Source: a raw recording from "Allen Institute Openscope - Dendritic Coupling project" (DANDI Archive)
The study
The authors image awake, head-fixed mice, free to run on a wheel, while they watch Gabor-patch sequences and natural movies whose patterns are violated in later sessions. It asks whether coupling between apical dendrites and cell bodies depends on how well visual input matches predictions.

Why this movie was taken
It is one of many recordings, not chosen for what it shows, and may be uneventful. Male mouse 631188 (Rbp4-Cre;Camk2a-tTA;Ai93, 137 days old), anteromedial visual area; two-photon GCaMP6f in layer 5 pyramidal neurons, brighter when calcium rises with activity. Two planes recorded together at 10.7 Hz: left, nominal 110 µm, aimed at apical dendrites; right, nominal 300 µm, aimed at cell bodies. Bright cells may ghost at the same spot in the other panel. Blank screen 0-9.8 s, then regular 'fixed' Gabor sequences to 44.4 s (four 0.3 s images, 0.3 s blank, every 1.5 s; no violations). Running speed is 0 cm/s until about 35 s, then 0-3. Motion-corrected and denoised by the authors; 3 raw frames averaged per frame (160 frames, about 0.28 s each), so fast events are blurred. Contrast is fixed but separate per panel; scale not recorded.

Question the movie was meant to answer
How does calcium activity in each plane behave during blank screen and regular sequences, and are the planes related?

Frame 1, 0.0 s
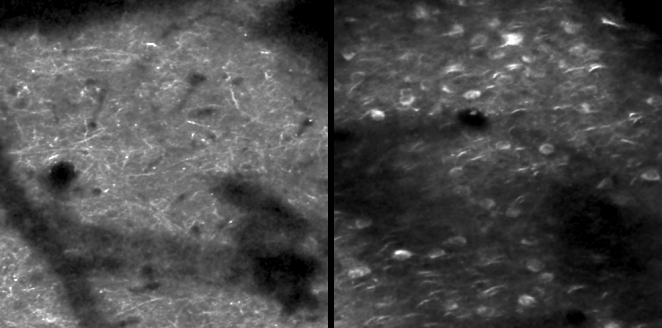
Layer 5 pyramidal neurons are the output cells being followed here. Each has a cell body deep in the cortex and an apical trunk that climbs toward the surface and branches into a tuft. In other work, inputs near the cell body carry much of the feedforward drive, while upper dendrites receive more feedback from other areas. Back-propagating spikes and dendritic calcium spikes can link the two compartments. The experiment asks whether that link depends on how predictable the visual input is; this recording covers only a blank screen and regular sequences.

In the shallow plane, fine dendrites and bright points form a dense mesh, interrupted by blood vessels and their shadows. In the deeper plane, many cell bodies appear as rings because GCaMP6f is largely kept out of the nucleus. The short, aligned streaks between them are probably apical trunks cut obliquely.

The mouse is still and facing a blank screen, so any activity now would be spontaneous. One cell body in the upper part of the deep plane and a few others far outshine their neighbours, but a single frame cannot separate raised calcium from heavier indicator expression or a filled nucleus. Nor can it show which dendrites belong to which cell bodies.

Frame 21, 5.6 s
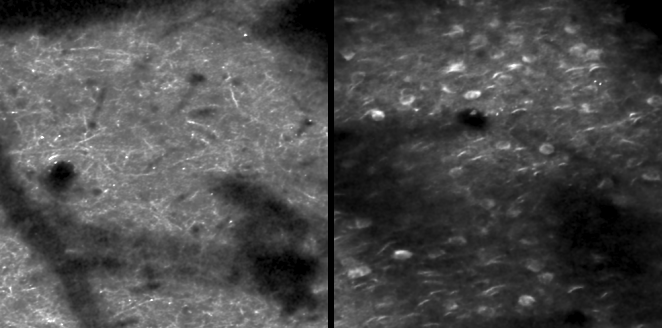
With the screen blank and the mouse still, individual layer 5 neurons fire in brief, scattered bouts. The outstanding cell body in the upper deep plane fades within about 0.8 s, so its brightness was the tail of a calcium transient. Other cells then take turns: one at the lateral edge is up by 0.3 s, dips and peaks again at 1.7 s, so it fires at least two bouts; a neighbour beside the dark shadow leaps at 2.5 s and fades slowly over the next 2 s, as expected from a longer burst; one higher up peaks at 3.4 s. Several other bright cells stay steady, more consistent with strong expression or high resting calcium.

Two adjacent puncta in the deep plane begin to brighten after 4 s, are clear by 4.7 s and still bright at 5.6 s. They are probably axonal boutons or small dendritic profiles.

In the shallow plane, a few short segments bright at the start fade, and another near the upper vessel lights briefly at 3.6 s. Timing alone cannot assign these to the active cell bodies. Behind the single cells, the finer mesh of both planes rises and falls together by a few per cent, so the surrounding network also fluctuates without any stimulus.

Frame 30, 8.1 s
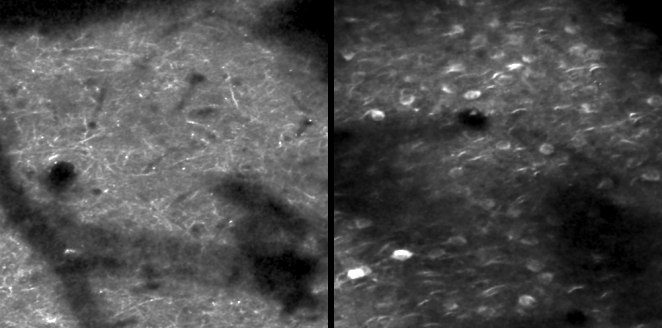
Still without a stimulus, single-cell firing now gives way to a shared event across the layer 5 network. The cell body bordering the vessel brightens sharply between 6.1 and 6.4 s and is nearly back to its starting level by 7.3 s, as expected from a short spike burst followed by calcium clearance. Then, between 7.8 and 8.1 s, a cell body at the lower edge of the deep plane jumps in brightness, a nearby cell that was already bright and beginning to rise brightens further, and the diffuse mesh of both planes rises with them, from its low point at 7.0 s by about 12% in the deep plane and 7% in the shallow one. A rise this widespread points to shared spontaneous input, such as a brief change in cortical state, rather than a coincidence of two cells. The second cell also shows that high baseline brightness does not mean inactivity.

The two adjacent puncta have faded by 8.1 s, so their raised calcium was temporary.

The shallow plane's new bright spot at 8.1 s sits where the second cell lies in the deep plane, so it is probably a ghost rather than dendritic coupling.

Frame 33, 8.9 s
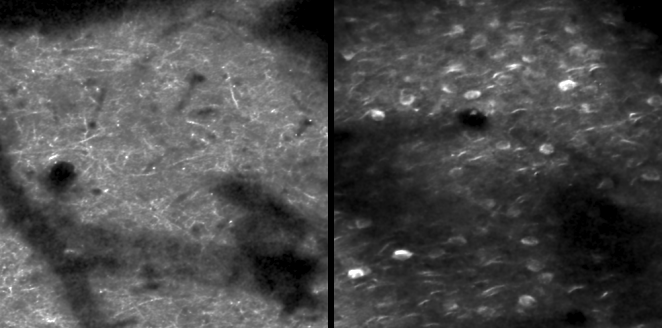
The shared spontaneous event runs on for under a second and then breaks up, before any Gabor appears. The lower-edge cell that jumped at 8.1 s is brightest at 8.4 s and dims clearly by 8.9 s, with calcium clearance and indicator unbinding shaping the decline. Its bright neighbour falls more gradually.

Other neurons join late. Below the centre, a cell body is brightest at 8.4 s and weakens by 8.9 s, while a separate short process, probably an apical trunk, peaks at 8.7 s. Their overlap could reflect one neuron or shared input, as no visible connection joins them. In the upper deep plane another neuron becomes bright at 8.7 s and brighter still at 8.9 s, when the rest are falling.

In the shallow plane, a spot matching the lower-edge cell stands out at 8.4 s and fades with it, strengthening the ghost explanation. The diffuse mesh of both planes stays raised through 8.7 s and is sinking by 8.9 s, and a few short shallow segments light at 8.7 s. Upper dendrites therefore share the event as a whole, but none can be tied to a particular soma.

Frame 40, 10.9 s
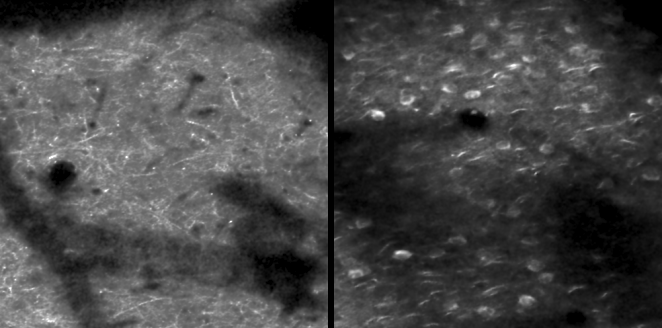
The layer 5 neurons settle from their spontaneous event, and the first Gabor sequence, starting at 9.8 s, brings only a modest rise. The upper deep-plane neuron loses most of its brightness between 8.9 and 9.2 s and is near its neighbours' level by 9.5 s, so its firing probably stopped around 8.9 s. The lower-edge cell and the cell body below the centre also dim; their declines began before the stimulus and so cannot be called visual suppression.

At 10.1-10.3 s, 0.3-0.5 s into the sequence, the cell body that outshone the others at 0.0 s brightens again, by rather less than before, and has dimmed by 10.6 s. The diffuse mesh of both planes rises with it, by about 6% in the deep plane and 4% in the shallow one at 10.3 s, and falls back by 10.9 s. This is the timing expected if the Gabors drove many weak inputs and fine processes while few cell bodies spiked strongly. One sequence cannot establish it, because the mesh also fluctuated under the blank screen.

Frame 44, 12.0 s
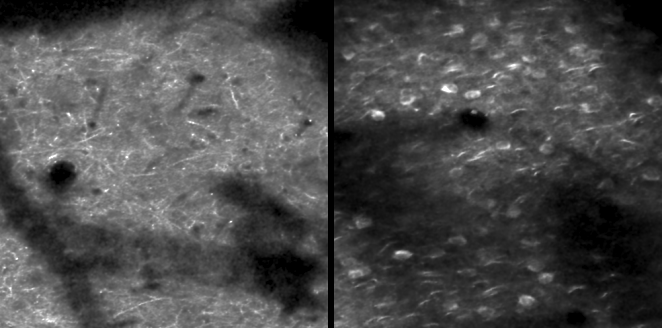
Several layer 5 neurons fire close together during the second Gabor sequence, which began at about 11.3 s, and the surrounding network rises with them. A cell body just to one side of the vessel jumps in brightness between 11.5 and 11.7 s and is still well raised at 12.0 s. A smaller one at the vessel's edge and another higher up also peak at 11.7 s but have mostly faded by 12.0 s, as expected if they fired fewer spikes.

By 12.0 s, a curved process in the upper deep plane and thin streaks below the vessel, probably dendrites, have brightened. They lag the cell bodies, so they may belong to other neurons.

The diffuse mesh, at its lowest near 11.2 s, climbs by about 12% in the deep plane and 7% in the shallow one by 12.0 s. In other visual cortex work such neuropil responses are more reliable than those of neighbouring somata (PMC5519560). A similar, smaller rise accompanied the first sequence, so visual drive is becoming likely for the network, though not yet for these particular cells. No shallow branch stands out above the general rise.

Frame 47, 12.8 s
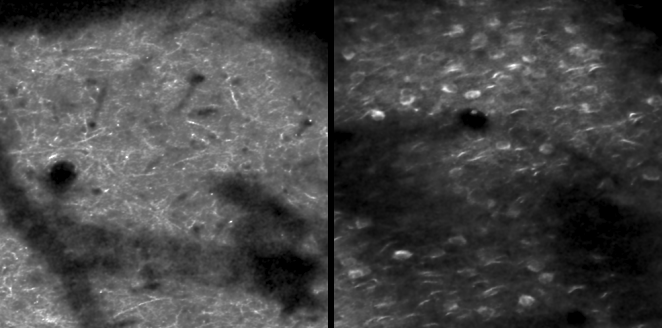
The network recruited by the second Gabor sequence is recovering, while one process shows a brief new calcium rise. The cell body to the side of the vessel stays bright at 12.3 s, then dims clearly by 12.6 s and further by 12.8 s, so its firing has probably stopped or slowed. The curved process and the streaks below the vessel also fade, though less abruptly in the streaks.

A thin oblique process farther from the vessel, probably an apical dendrite, lights at 12.3 s, weakens by 12.6 s and is almost back to its surroundings by 12.8 s. Thin dendrites generally clear calcium faster than cell bodies because they have more membrane per volume, which could explain this shorter transient. Its parent cell body cannot be identified.

The diffuse mesh falls in both planes at once, most steeply between 12.3 and 12.8 s, through the final Gabor image and the blank, and ends below its level before the sequence in the deep plane. The decline fits fading visual input plus calcium clearance, and need not be a response to stimulus offset. No individual shallow branch stands out.

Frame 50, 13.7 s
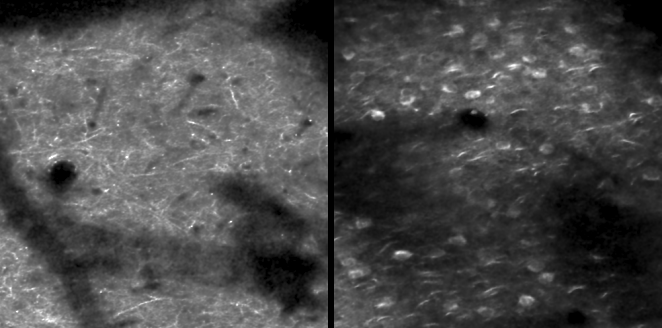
Upper dendrites now produce their clearest calcium event so far, and one deep profile fires with them. By 13.1 s a long, forked branch at the lower edge of the shallow plane, a separate segment beside it and a short piece by the vessel shadow have all lit, the first two in one step of about 70-80%. All stay near peak at 13.4 s and most have collapsed by 13.7 s, with the piece by the vessel slowest. The shared timing and extended lengths suggest branches of one apical tuft, invaded by back-propagating spikes or a dendritic calcium spike, although shared input to separate neurons would look similar.

In the deep plane, a small elongated profile in the shadowed region lights at 13.1 s, peaks at 13.4 s and fades more slowly. It lies away from every active branch, so crosstalk does not explain it. It could be the trunk or edge of the same neuron, but no link is visible. An upper deep-plane cell body brightens only as the dendrites fade, making it an unlikely source.

The event begins just after the third sequence starts, near 12.8 s, but nothing similar accompanied the first two. Visual drive of this tuft remains unproven.

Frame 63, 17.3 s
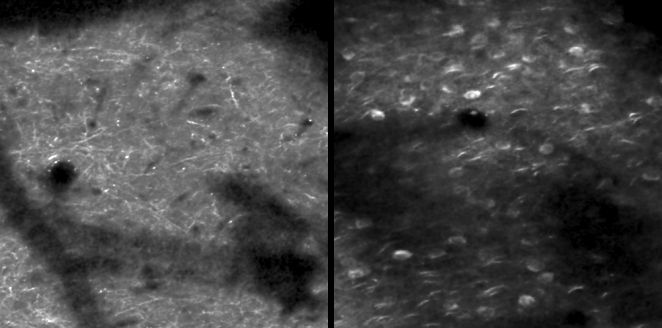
Firing moves to another small set of layer 5 neurons, and some fine shallow processes join in. The upper deep-plane cell active at 13.7 s fades by 14.8 s. Across the plane, another soma starts to brighten by 15.6 s, jumps to a peak at 15.9-16.2 s and drops by 16.8 s, consistent with a spike burst. The cell bordering the vessel fires twice, peaking at 15.9 s and again at 17.0 s with a dip between. The first rises seem to begin just before the fifth Gabor sequence, near 15.8 s, and grow during it, so a purely visual trigger is doubtful.

In the shallow plane, separate segments flash at 14.0-14.2 s. Scattered puncta, some lit by 15.6 s, are prominent at 16.2 s and fade by 17.3 s. They are probably boutons of beaded axons, and most lie away from the bursting soma's ghost position. They could belong to that neuron, but timing alone cannot show it.

The diffuse mesh of both planes rises during each of these sequences, least clearly in the fifth, and has sunk again by 17.3 s. The network therefore follows the stimulus more regularly than any single cell here.

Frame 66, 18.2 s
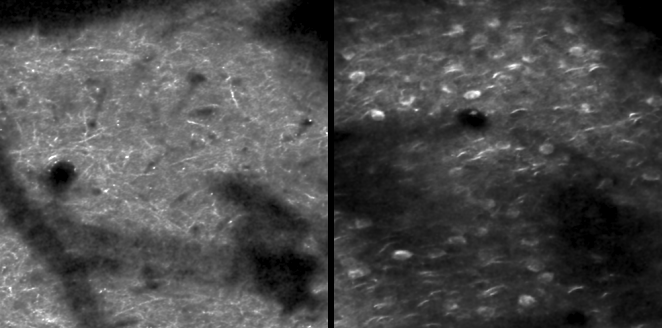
A new layer 5 neuron takes over while those active earlier recover. Its ring-shaped cell body, near the lateral edge of the upper deep plane, is faint at 17.3 and 17.6 s, slightly brighter at 17.9 s and clearly bright at 18.2 s. This build-up suggests several spikes adding calcium rather than one isolated spike. A thin process seems to leave this soma but brightens much less, if at all.

The rise falls within the sixth Gabor sequence, which began near 17.3 s. Earlier sequences brought no noted response from this cell, so a visual trigger for it is only possible. The network around it gives a stronger hint: the diffuse mesh, at a low at 17.3 s, rises by about 10% in the deep plane and 6% in the shallow one by 18.2 s, as it did in most earlier sequences.

Across the upper deep plane, another soma dims as its calcium clears. The cell bordering the vessel is back near its resting level by 17.6 s, so its second burst has ended.

In the shallow plane, a short dendritic segment fades and no branch lights strongly with the new soma, though its tuft may lie outside this thin plane.

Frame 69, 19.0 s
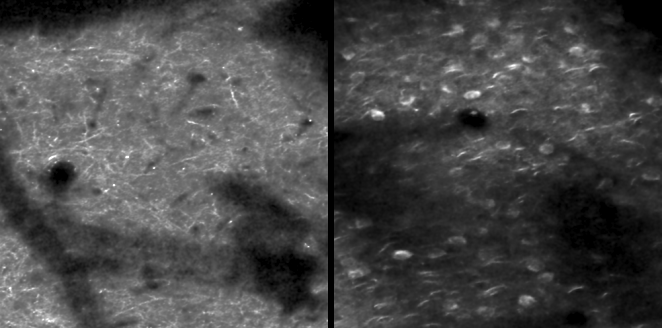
The newly active layer 5 neuron at the lateral edge stops firing, or nearly so. Its ring-shaped soma is slightly dimmer at 18.4 s, drops clearly by 18.7 s and approaches its neighbours' level by 19.0 s, so its calcium rise was a short burst.

As it declines, a long, thin process crossing the upper deep plane lights along much of its length at 18.4 s, having been barely visible at 18.2 s, and largely fades by 18.7 s. Fainter wavy processes nearby follow a similar course. Their near-simultaneous rise along such lengths suggests spikes propagating through thin dendrites or axons, followed by fast clearance. They peak after the soma and show no clear connection to it, so they may belong to another neuron.

In the shallow plane, a few scattered puncta, probably boutons, brighten around 18.7-19.0 s. The diffuse mesh of both planes sinks over the same moments, as the sixth sequence ends, so the puncta go against the general decline. The deep processes light near the end of the sequence, but one occurrence cannot establish visual drive. The cell bordering the vessel is near its usual level, which is bright even at rest.

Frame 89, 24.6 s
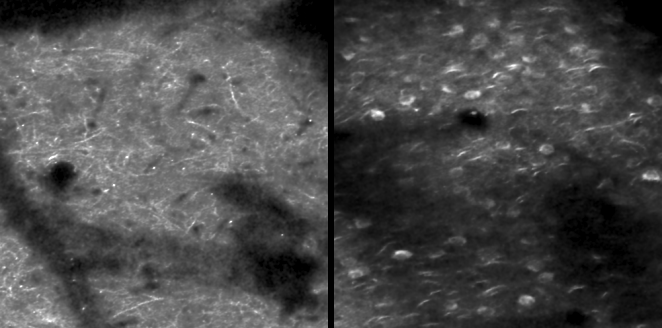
The same set of upper dendrites fires again, and so does the same deep profile, strengthening the case for one neuron. At 23.7 s the forked branch at the lower edge of the shallow plane, its companion segment and the short piece by the vessel shadow light together, as near 13.1 s, with some fainter fragments; they have largely faded by 24.6 s. The small elongated deep profile in the shadowed region rises at 23.5-23.7 s and falls with them. Over the recording so far the two follow each other almost exactly, and they lie apart, so crosstalk does not explain them. A trunk feeding this tuft would fit, as would a back-propagating burst or dendritic calcium spike spreading through both; shared input to separate cells remains possible. Both events begin within half a second of a sequence onset, but most sequences brought none.

Elsewhere single neurons take turns: one soma peaks at 19.6 s, another at 22.6 s, and a lateral-edge soma fires at 24.3-24.6 s, too late to be the source of the tuft event. A shallow segment bright at 21.8-22.1 s matches a deep process lighting at the same place and time, so it is probably one structure and its ghost.

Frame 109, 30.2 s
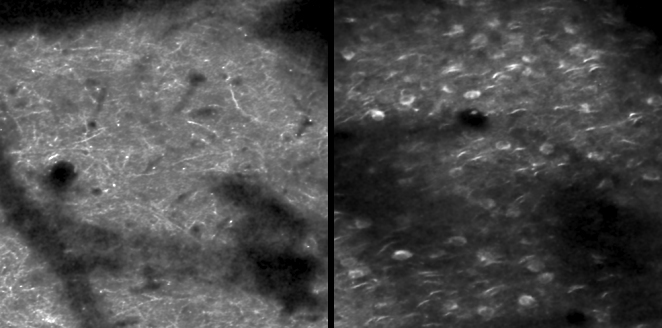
Layer 5 neurons keep firing in separate bouts, while one deep profile and a few shallow spots begin to flash together. The lateral-edge soma loses most of its brightness by 24.9 s, so its burst was short. In the lower deep plane, another soma rises slightly at 26.8 s, dips, then bursts with a peak at 27.7 s and fades by 29.3 s; the main burst starts late in one sequence and peaks before the next begins near 27.8 s, so it is not a response to that onset. A soma below the vessel peaks at 27.9 s, and a short process beside it lights only at 29.0 s, so it probably belongs to another neuron. By 30.2 s, small profiles in the shadowed region have newly lit.

An elongated profile near the far side of the upper deep plane, perhaps an apical trunk or a grazed soma, brightens at 25.4-25.7 s and more strongly at 28.5 s. A bright shallow spot beside a small vessel rises both times, and a second joins at 28.5 s. They lie elsewhere in the field, so ghosts are unlikely. Repeated co-activation fits parts of one neuron, though shared input could do the same. Each rise starts about half a second into a sequence.

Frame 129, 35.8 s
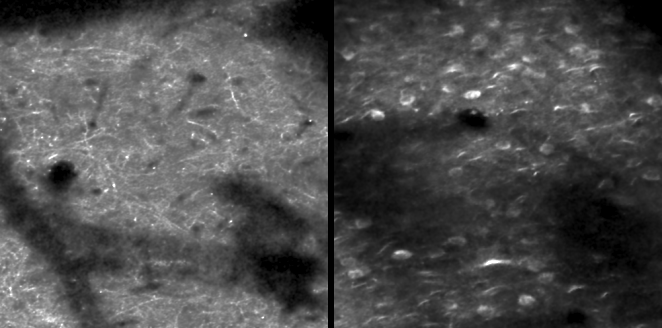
Layer 5 firing is still staggered, but one deep profile and a set of shallow segments flash together twice more. The elongated profile in the upper deep plane peaks at 31.6 and 34.6 s; at both times the shallow spot beside the small vessel, a second spot and a longer segment light with it. They do not share its position, so this repeated match is evidence for dendrites linked to a deep process, most simply one neuron. Each rise begins about half a second into a sequence, two sequences apart.

A lateral-edge soma in the lower deep plane bursts twice, peaking at 31.8 and 33.5 s. A soma in the shadowed region shares only the first, when several cells and the mesh of both planes rise together. The cell bordering the vessel is at rest at 33.8 s, rises from 34.6 s and stays raised at 35.8 s.

At 31.0 s, and again near 35.5 s, a process lights at the lateral edge of both planes in the same spot, probably one structure and its ghost. A streak in the lower deep plane, brightest at 35.8 s, likewise has a faint shallow match. The mesh is climbing in both planes by then, as running begins.

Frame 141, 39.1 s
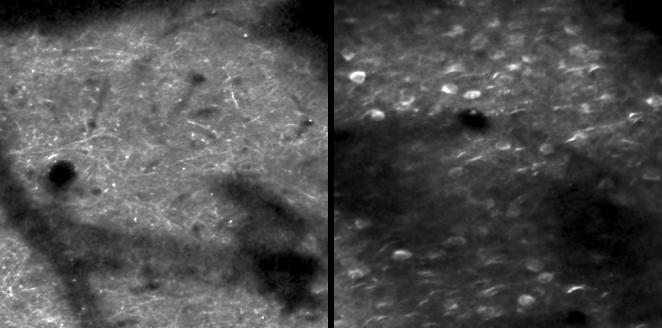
As the mouse begins to run, the layer 5 network becomes more active, though any one moment involves a minority of cells. The diffuse mesh of both planes is raised for about a second, from 35.8 to 36.6 s, by roughly 5-6% in the deep plane and 2-4% in the shallow one, then falls back near 37.1 s. Running-related arousal could do this, but the background shows only that running starts around then, and a slight focal shift during movement may add to it.

Between 38.5 and 39.1 s, a soma at one edge of the upper deep plane and another to the side of the vessel brighten sharply, and one at the opposite edge rises too. Shared visual input, during the sequence begun near 38.3 s, or arousal could recruit them together.

An oblique process in the middle of the deep plane, probably a dendrite or a grazed soma with its dendrite, lights at 37.4 s, peaks at 37.7 s, fades by 38.5 s and partly relights at 39.1 s. The streak bright at 35.8 s collapses by 36.3 s, and its faint shallow match is absent at 39.1 s, which fits a ghost. The new somatic activity has no clear upper-dendrite partner yet.

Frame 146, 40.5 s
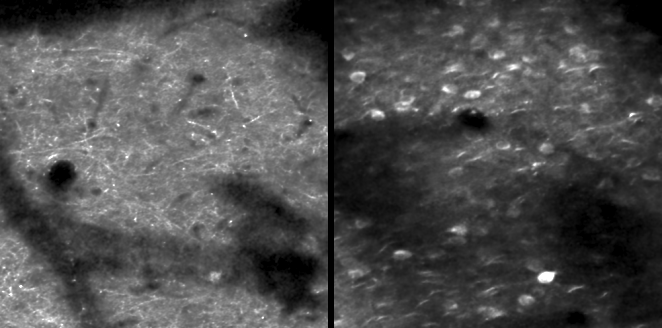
The joint bout in the upper deep plane ends, and a different layer 5 neuron fires the strongest burst of this interval. The edge soma and the one to the side of the vessel reach peak calcium at about 39.4-39.7 s and dim together by 39.9 s, so their shared activity was brief. The opposite-edge soma also fades. A soma with visible processes, lying between the first two, brightens at 39.4 s, sags and rises again at 40.2 s, probably through later spikes.

In the lower deep plane, a soma brightens modestly by 39.7 s and jumps by 40.2 s, staying bright at 40.5 s. Its rise begins before the sequence near 39.8 s, so a purely visual trigger is doubtful. By 40.5 s, a soma in the shadowed region and some puncta above it are also raised.

Brief shallow spots match the edge soma and the near-vessel soma at 39.4 s and the lower soma from 40.2 s, making ghosts more likely than coupled dendrites. The diffuse mesh of both planes rises with the joint bout, sags by 40.2 s and climbs again by 40.5 s, so the wider network shares these swings even though most cell bodies do not burst.

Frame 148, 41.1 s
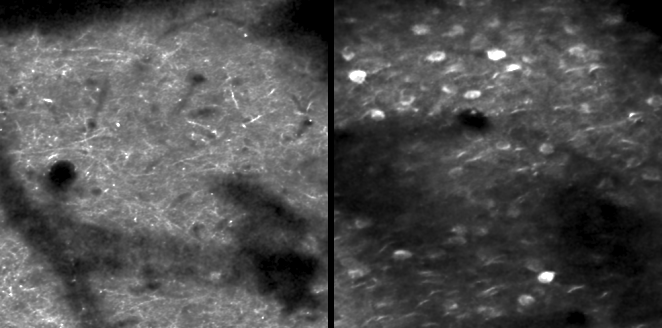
Several layer 5 neurons now fire in close succession, with some shallow dendrites and the wider network. In the upper deep plane, the edge soma bursts again by 40.8 s, about 1.4 s after its last peak, with a smaller cell farther from the edge and a compact profile, probably a grazed soma, rising too. Next to that profile, a soma ignites mainly between 40.8 and 41.1 s, so recruitment is staggered. The lower soma stays bright while the one in the shadowed region and the puncta fade.

In the shallow plane, several short segments and spots brighten by 40.8 s. Two match the edge soma and the lower soma in position, so those are probably ghosts. The others do not match a bright soma, and flash with the compact deep profile. Back-propagating spikes or shared input could explain that, but one occurrence cannot assign a branch to it.

The diffuse mesh peaks at 40.8 s, about 7% up in the deep plane and 4% in the shallow one. The rises come around the fourth Gabor image, about a second into the sequence, a similar phase to the edge soma's previous bout. Visual drive or running-related arousal is possible, but most cell bodies do not join.

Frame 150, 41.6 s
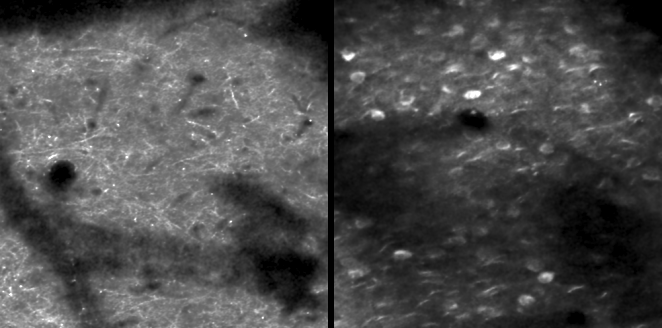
The joint bout in the upper deep plane breaks up at different speeds as two other layer 5 neurons gain calcium. The smaller soma loses most of its rise by 41.3 s, consistent with a few spikes, while the edge soma dims in steps through 41.6 s. The last to ignite stays very bright at 41.3 s and then loses about half of its rise by 41.6 s, so it lags the others mainly because it fired later. The lower-plane soma also drops sharply. Meanwhile, a soma at the extreme edge and the cell bordering the vessel brighten through 41.6 s. A new sequence begins near 41.3 s, but neither rise is clearly locked to it.

A thin process near the edge soma flares at 41.3 s as that soma dims, then fades, so it may belong to another neuron. A few puncta, probably boutons, light across the deep plane by 41.6 s.

In the shallow plane, several of the recently active segments dim and no new branch clearly joins the rising somata. The diffuse mesh falls in both planes at the same time, from about 6% to slightly below its usual level in the deep plane, so the bout ends as a network event and not only cell by cell.

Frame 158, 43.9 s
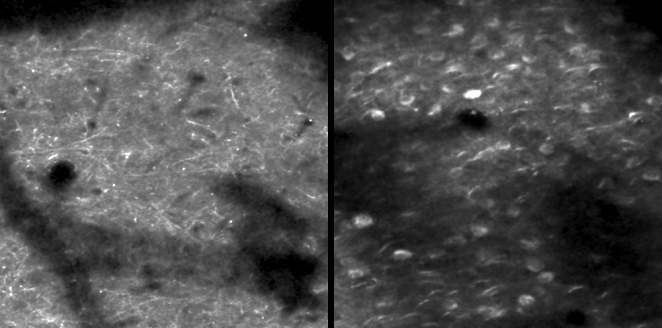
The joint bout ends and firing passes to other layer 5 neurons, while the cell bordering the vessel bursts again. The late-igniting soma and the extreme-edge one dim by 41.9 s and are near their surroundings by 42.5 s, so their firing had stopped. A neighbour along the shadow edge lights by 41.9 s, peaks around 42.2 s and declines slowly. The vessel cell fades through 42.7 s, rises at 43.0 s and stays high to 43.9 s. That second burst begins close to the sequence starting near 42.8 s, but its activity has outlasted single sequences before, so visual drive is unproven.

At 42.5 s, a lower soma and one at the far edge are bright while several shallow segments light; all weaken by 42.7 s. A shallow spot at 42.2 s sits over the shadow-edge soma and is probably its ghost. The other segments match no bright soma, though a small deep profile in the shadowed region shares their timing; one coincidence cannot prove coupling.

A long process below the vessel, probably a dendrite, peaks at 43.6 s and has lost about half its rise by 43.9 s, a quicker decline than the somata show. An edge soma in the shadowed region ignites only by 43.9 s.

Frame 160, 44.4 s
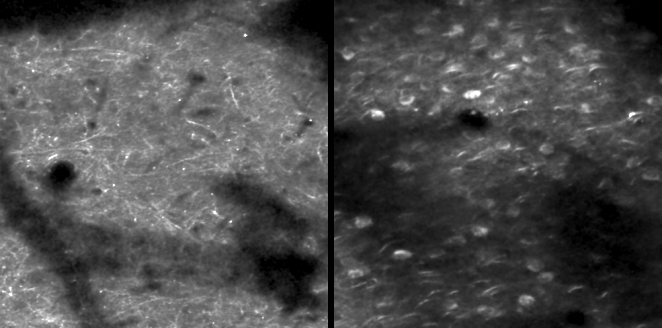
The recording ends with the last burst subsiding. The layer 5 cell bordering the vessel dims from 43.9 to 44.4 s as its firing slows or stops. The long process below it loses more of its brightness by 44.1 s and 44.4 s, and a small soma along the shadow edge also fades. The edge soma in the shadowed region holds until 44.1 s, then dims, while another soma there brightens gradually. The diffuse mesh of both planes rises once more, to a peak near 44.1 s, and falls by 44.4 s. The final blank falls within this interval, but calcium clearance alone could give that fall.

In the shallow plane, a curved segment at the edge lights by 44.1 s and a small branched profile by 44.4 s. Neither matches a bright deep soma, so ghosts are unlikely, yet no parent can be assigned.

Overall, strong bursts stayed sparse and staggered under blank screen and regular sequences alike, while the finer mesh of both planes rose in most sequences. Two sets of shallow branches repeatedly fired with deep profiles lying elsewhere, probably as parts of the same neurons. The link could not be traced, and neither deep profile is clearly a cell body.

